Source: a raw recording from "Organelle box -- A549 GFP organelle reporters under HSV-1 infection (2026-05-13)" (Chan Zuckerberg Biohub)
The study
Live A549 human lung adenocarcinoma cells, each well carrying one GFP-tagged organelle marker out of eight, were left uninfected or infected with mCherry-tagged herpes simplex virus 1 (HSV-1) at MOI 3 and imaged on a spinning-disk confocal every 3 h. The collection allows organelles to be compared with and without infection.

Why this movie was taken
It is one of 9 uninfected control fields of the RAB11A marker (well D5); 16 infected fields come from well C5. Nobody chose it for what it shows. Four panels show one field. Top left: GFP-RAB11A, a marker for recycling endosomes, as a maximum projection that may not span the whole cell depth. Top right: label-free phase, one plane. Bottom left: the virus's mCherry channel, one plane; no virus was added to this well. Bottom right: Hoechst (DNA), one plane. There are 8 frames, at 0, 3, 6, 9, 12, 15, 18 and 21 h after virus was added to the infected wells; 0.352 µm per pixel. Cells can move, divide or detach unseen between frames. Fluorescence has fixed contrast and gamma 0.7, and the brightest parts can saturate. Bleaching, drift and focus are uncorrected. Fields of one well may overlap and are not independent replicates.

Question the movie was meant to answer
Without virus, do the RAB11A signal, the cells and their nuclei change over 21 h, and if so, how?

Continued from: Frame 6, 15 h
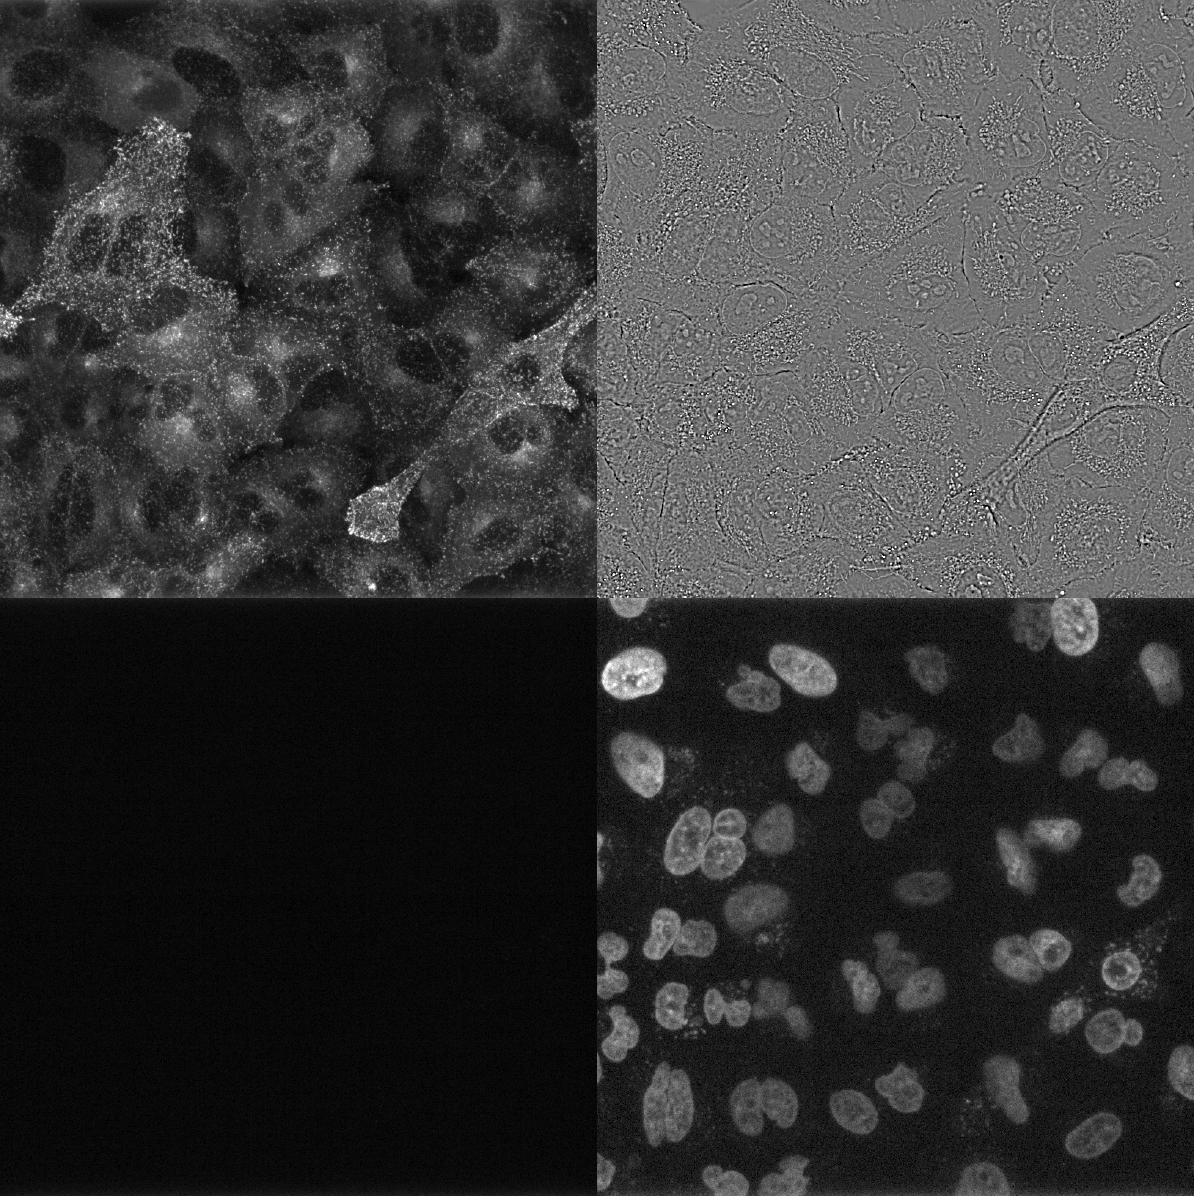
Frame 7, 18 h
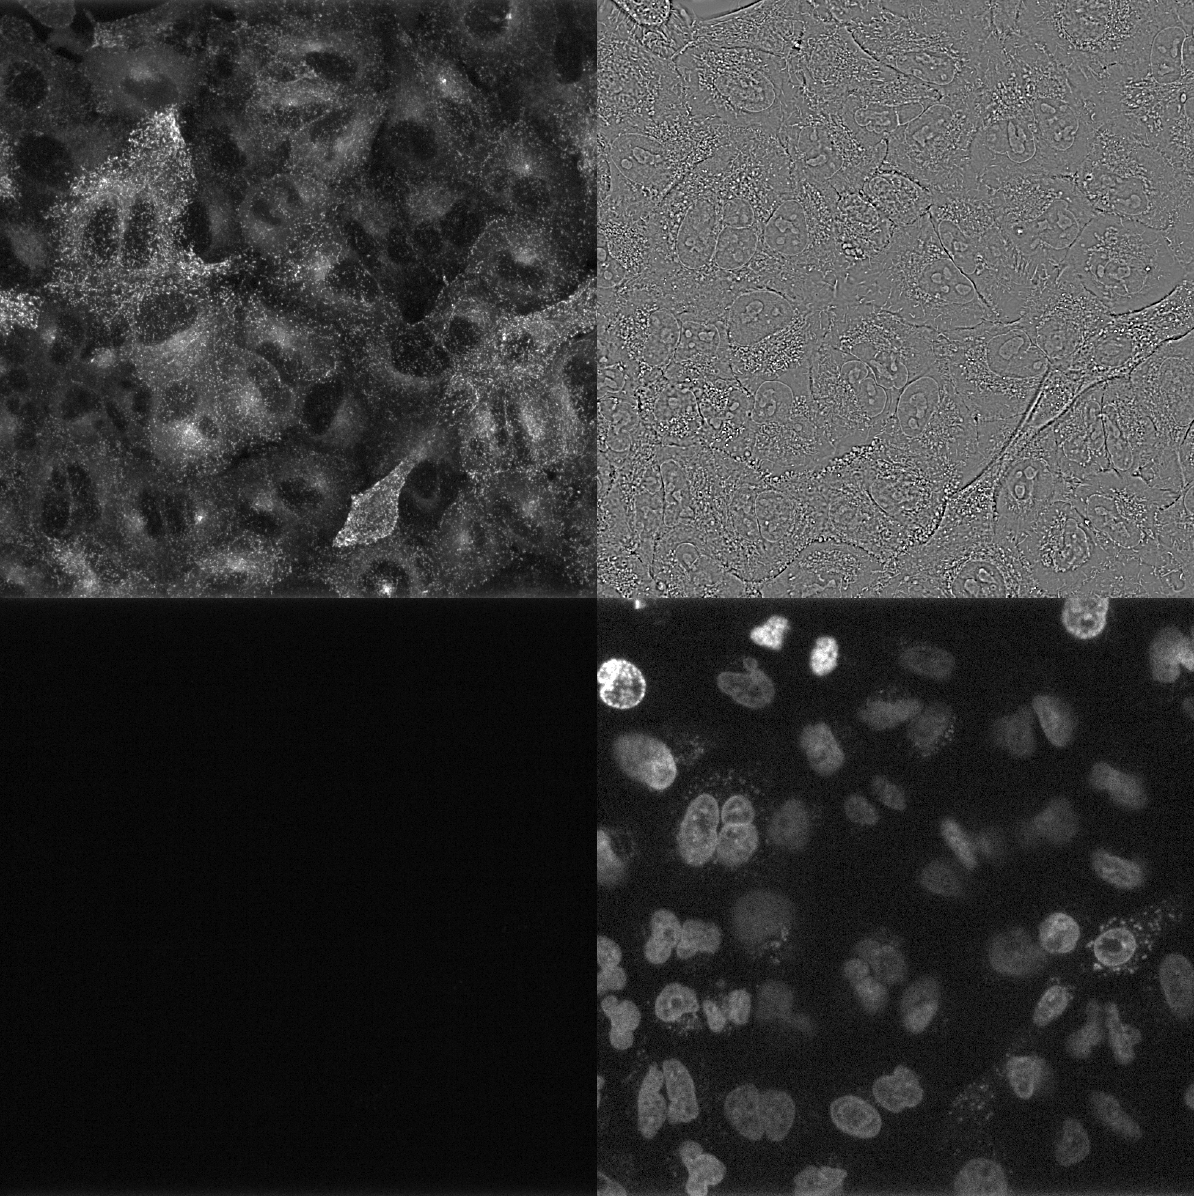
Division continues, so the absence of mitotic figures at 15 h does not mark an exit from cycling. Near the top, a large smooth nucleus has been replaced by two small, bright, compact ones, probably daughters whose chromatin is still decondensing. At the left edge, another large nucleus has become round, brighter and coarsely granular, as expected in prophase. A cell in the upper-left corner has rounded, opening dark clefts between it and its neighbours, with a sliver of bright chromatin that suggests mitosis, though the field edge cuts it off.

By contrast, the RAB11A-bright triangular cell still holds its tight group of three nuclei, favouring one stable multinucleate cell, perhaps after failed cytokinesis. Its RAB11A is spread as puncta around a broad, loose pool instead of the tight juxtanuclear patch it had at 0 h, a change reached without visible mitosis. Other cells keep RAB11A beside their nuclei, in several as a small, sharp focus, probably near the centrosome. The elongated bright cell's long process persists in phase. Many central nuclei have blurred out of the plane, so their dimming is not DNA loss. mCherry stays dark.

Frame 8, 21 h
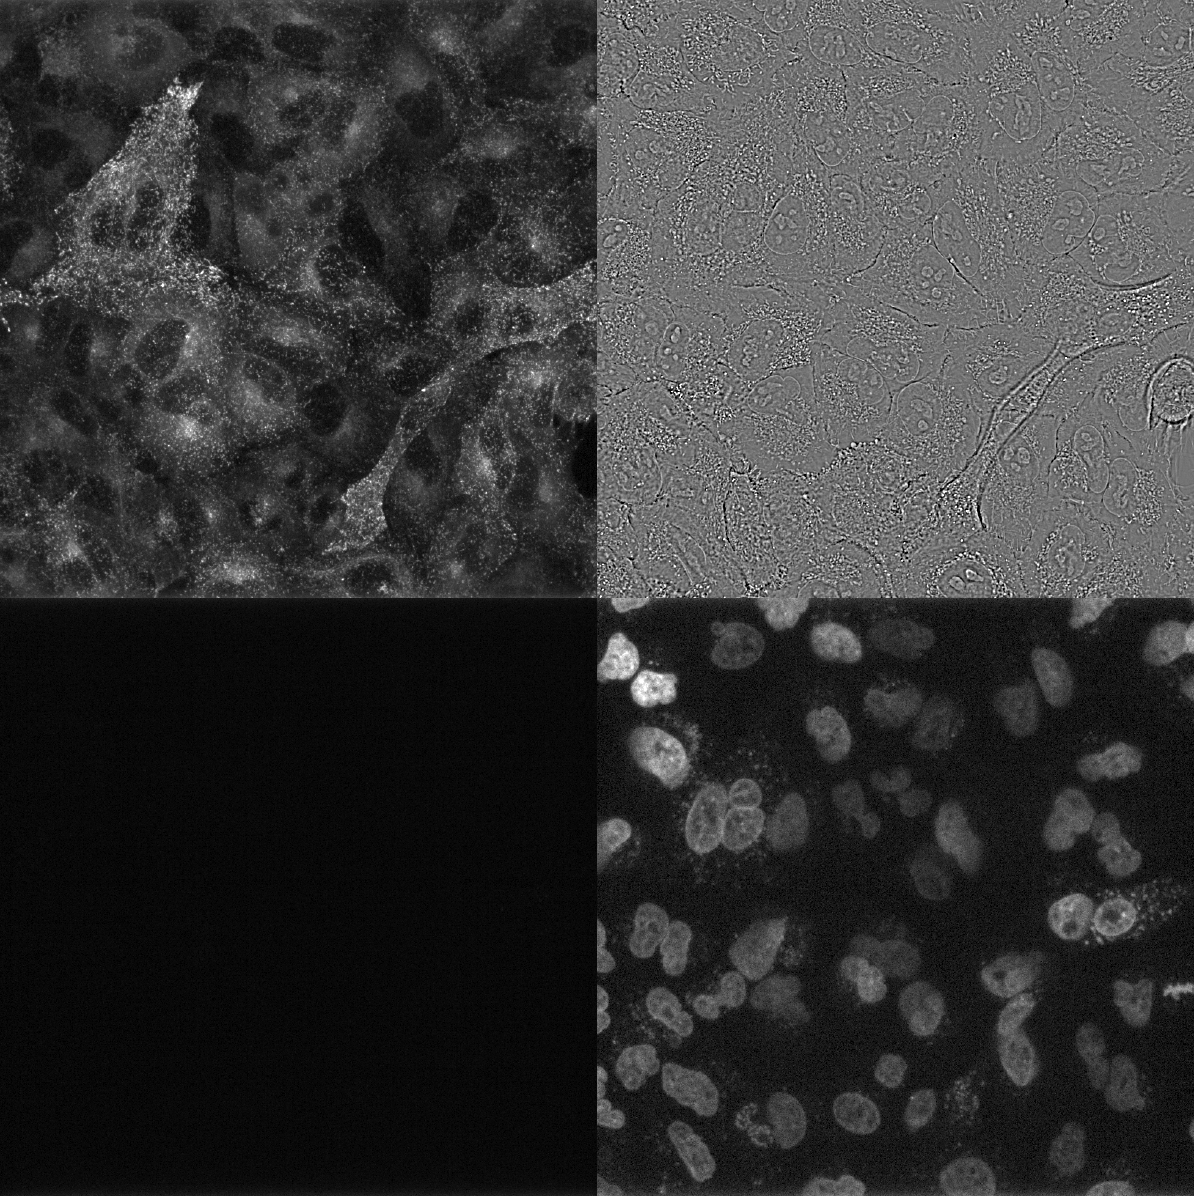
The uninfected cells are still cycling, and this interval confirms two of the 18 h readings. The prophase-like nucleus at the left edge has been replaced by two bright, compact, lobed nuclei, probably daughters, while the earlier compact pair near the top has enlarged and dimmed as its chromatin decondensed. At the right edge, a new cell has reached metaphase: an oval nucleus has given way to a chromosome plate, and the cell has rounded onto retraction fibres beside a fresh gap. The corner gap has closed.

The three-nucleus cell persists, and many neighbours still have lobed nuclei. Near the lower left, one of two touching nuclei that had lain together since 0 h is gone, and beside the survivor lie two clusters of small Hoechst-positive bodies. The missing nucleus has probably broken into micronuclei, through a failed mitosis or early death, although it could have moved away from dye-filled vesicles. No shrunken dying cell shows in phase there. Several blurred nuclei have sharpened, supporting the focus explanation.

Interphase cells mostly keep RAB11A beside their nuclei. Over 21 h without virus, then, division, crowding and nuclear shape changed, but RAB11A showed no lasting sheet-wide redistribution. mCherry stayed dark.

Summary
RAB11A-positive recycling endosomes return internalised proteins to the cell surface. In these virus-free cells, the compartment usually concentrated beside the nucleus while puncta spread outward, in a sheet that was moving and dividing. From 0 to 15 h, crawling, spreading and added cells closed the large gap, about 5,300 µm² at the start. Mitoses appeared at several times: metaphase at 3 h, anaphase or telophase at 6 h, anaphase at 9 h, two metaphases at 12 h, and another metaphase at 21 h. At 12 h the two dividing cells had rounded, with RAB11A spread through the body. By 15 h flat cells with paired nuclei and juxtanuclear RAB11A occupied those sites, so the dispersal was probably temporary. In HeLa cells the RAB11 effector FIP3 is likewise cytosolic in metaphase and gathers on membranes over the centrosome by anaphase [PMC3310825]. No mitotic figure was caught at 15 h, but about four divisions had finished since 12 h, so cycling never visibly paused. Nuclei rose from roughly 40 to nearly 70, and many were lobed throughout. The brightest cell stretched into a long process but never visibly separated.

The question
The movie answers this partly. Cells and nuclei clearly changed without virus: gaps closed (0 to 15 h), cells divided in every interval, and lobed or multiple nuclei were present from 0 h and still common at 21 h. RAB11A organisation changed most sharply with mitosis (12 to 15 h). Across the sheet, cluster contrast fell only slightly, although one multinucleate cell lost its tight patch without dividing. GFP signal over the cell area fell by about a quarter, as it did in two other uninfected fields of the well, and the brightest cell dimmed by about half; bleaching, spreading and focus are not separated from a true loss of RAB11A. The mCherry channel stayed dark throughout. This is one field and cannot by itself show what infection adds.

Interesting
1. Daughter nuclei were often lobed. The cell in telophase at 6 h gave lobed nuclei that lasted to at least 12 h, and lobed bodies flanked a 12 h plate site at 15 h. At 21 h one nucleus of a long-lived touching pair was gone and clusters of small Hoechst-positive bodies lay in its place. Segregation errors or faulty nuclear reassembly could cause this, perhaps worsened by Hoechst and light. Confidence is moderate, since early G1 nuclei can be irregular. Image H2B and lamin every few minutes, with and without Hoechst.

2. One RAB11A-bright cell apparently kept three nuclei from 0 to 21 h without visibly dividing, while its tight juxtanuclear RAB11A patch loosened into a broad pool and scattered puncta. Failed cytokinesis followed by arrest is possible, and excess RAB11A might contribute, because RAB11 is associated with abscission in other cells [PMC12395799]. Confidence is moderate for persistence and loosening, low for cause. Label membranes, centrosomes, p21 and EdU, and compare expression levels.

3. Hoechst-positive specks outside nuclei, mostly around the brightest cell at 0 h, surrounded more cells by 21 h. Counts rose about fourfold here and about three- to fourfold in two other uninfected fields. They could be dye in lysosomes, cytoplasmic DNA fragments or contamination. Confidence is high for the increase, low for identity. Use LysoTracker, anti-DNA staining, DNase after permeabilisation and a mycoplasma test.

